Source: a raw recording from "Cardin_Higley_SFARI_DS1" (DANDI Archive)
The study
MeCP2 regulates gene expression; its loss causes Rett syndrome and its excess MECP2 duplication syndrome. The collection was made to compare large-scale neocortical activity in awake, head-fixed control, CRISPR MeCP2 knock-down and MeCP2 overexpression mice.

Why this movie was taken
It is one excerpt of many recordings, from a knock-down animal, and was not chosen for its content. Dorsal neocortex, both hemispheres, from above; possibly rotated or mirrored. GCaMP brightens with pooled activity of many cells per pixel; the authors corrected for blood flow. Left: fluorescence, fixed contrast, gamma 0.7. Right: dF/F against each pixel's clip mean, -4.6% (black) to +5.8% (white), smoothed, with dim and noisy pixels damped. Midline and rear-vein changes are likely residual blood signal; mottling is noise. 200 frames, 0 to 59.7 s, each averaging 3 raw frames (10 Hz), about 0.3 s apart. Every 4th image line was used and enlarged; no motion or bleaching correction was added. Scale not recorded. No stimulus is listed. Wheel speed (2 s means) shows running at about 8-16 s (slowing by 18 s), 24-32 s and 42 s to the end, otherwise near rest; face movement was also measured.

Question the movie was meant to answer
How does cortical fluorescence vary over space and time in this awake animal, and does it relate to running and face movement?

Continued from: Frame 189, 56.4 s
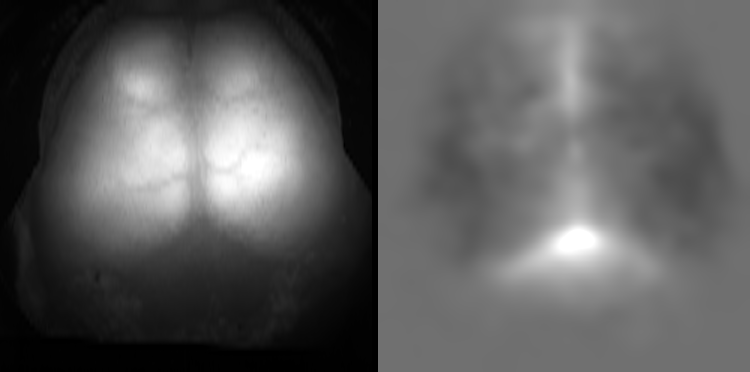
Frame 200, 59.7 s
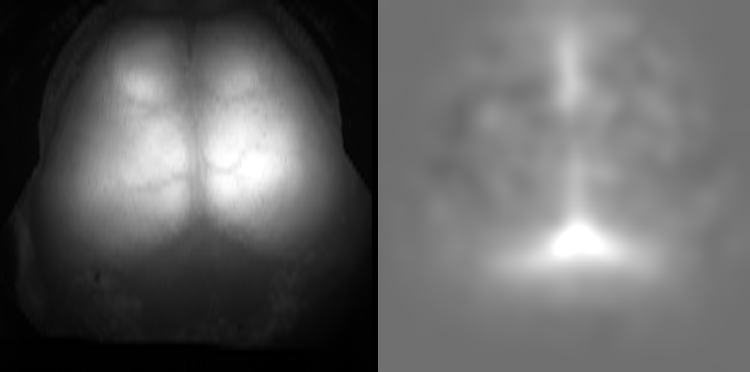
While the mouse keeps running, the cortex fluctuates around its mean without another strong surge. Both hemispheres briefly recover at 56.7 s, dip again by 57.3 s, and rise to about 1% above their mean at 57.9-58.2 s. They fall back to the mean within 0.3 s, reach a low at 58.8 s, then return to slightly above the mean at 59.4-59.7 s. Small changes in pace or arousal could drive these swings. The average face movement is near its highest of the clip over 58-60 s while cortex stays near its mean, so more facial movement does not simply mean more cortical activity; the 2 s averages cannot test individual movements.

The rear vein exceeds the display limit at 58.2 and 59.7 s and dims during the intervening fall, so residual blood signal may carry much of the shared change; the opposition I stressed at 56.4 s was only momentary. Uneven lows, posterolateral in one hemisphere at 57.0-57.3 s and over central, posterior and lateral cortex of the same one at 58.8 s, are better candidates for local drops in firing, though brief.

The central-to-frontal arc does not clearly return, so running does not sustain it continuously.

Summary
In this awake mouse, cortical populations shift between low, surging and modestly active states. Each pixel's GCaMP follows pooled calcium entry as neurons fire, with residual blood signal added. From other work, arousal neuromodulators, thalamic input and callosal links coordinate the hemispheres.

Both hemispheres began low near rest (0 s). Broad surges accompanied the three runs, peaking near 9.0-9.3, 26.1 and 42.9 s, and each faded within about a second or two while running continued. Weaker central-to-frontal activity, probably motor and limb somatosensory, often remained as posterior cortex fell (13.2, 14.7, 27.9-30.3, 47.4-47.7, 54.0 s). Rest brought paired central lows (19.8, 35.4-39.3 s) and sheet-wide plunges (22.8, 33.9-34.2 s). Further surges came mid-run (50.7-51.6, 53.1-53.4 s), then fluctuations around the mean until 59.7 s. In other mice, spontaneous running also starts with a widespread rise that diminishes in steady walking [PMC10120783], and noradrenergic axons signal onset briefly while cholinergic axons stay active [PMC10238096]. The rear vein often changed with the cortex, so the sizes of shared swings are uncertain; the image did not shift sideways with them, so in-plane movement is an unlikely cause.

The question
The movie answers in part. Fluorescence varies as fast bilateral swings combined with regional patterns. At 2 s resolution it follows running closely: mean cortical signal correlates with wheel speed (r about 0.90), averaging about 1.2% above the clip mean in running windows and 1.5% below it at rest, with one exception, the rise at 6.3-7.5 s. Central areas differ most between running and rest. Within runs the link loosens: levels fell during running (27.3, 56.4 s) and surged without a new onset (50.7, 53.1 s). The 24-26 s wheel average is only 5 cm/s, so the second surge (25.8 s) probably coincides with the true start. Average face movement also rises with running and tracks cortex (r about 0.8), but it adds little once wheel speed is allowed for, and within running windows it shows no clear relation. Three runs and 2 s averages establish neither order nor cause. Another recording of this mouse and one control animal show the same rise with running (r 0.93 and 0.84), so the relation is not peculiar to this recording, and nothing here can be attributed to MeCP2 knock-down.

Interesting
1. Posterior cortex quiets while central cortex holds on in all three runs. In other mice, running depolarises limb motor cortex steadily, but visual cortex only at first [PMC5883328]. The reverse order at onset is weak: central patches lagged by up to 0.4 s in run three (42.0-42.4 s), slightly in run two, and not measurably in run one. Confidence is moderate for the sustained split, low for onset order. Align full-rate imaging to exact wheel and pupil onsets over many runs, in darkness and light.

2. The posterolateral surge is stronger in the same hemisphere in runs two and three (26.1, 42.9 s), and slightly in run one. It is not consistent in another recording of this mouse, which argues against a fixed optical or expression bias and could mean lateralised visual or whisker input. Confidence is moderate that it recurs here, low that it is neural. Compare sessions, block one eye, and inspect the reference channel used for blood correction.

3. The rear vein is near or below its mean as some surges begin (9.0, 42.6, 50.7 s), then brightens as they fade (10.2, 26.7 s) and stays bright through most of each run. In other mice, haemoglobin in the large draining veins falls early in locomotion [PMC11931294], so the vein may report emptying rather than activity. Confidence is low to moderate. Measure lags against haemoglobin imaging and a calcium-insensitive fluorophore.

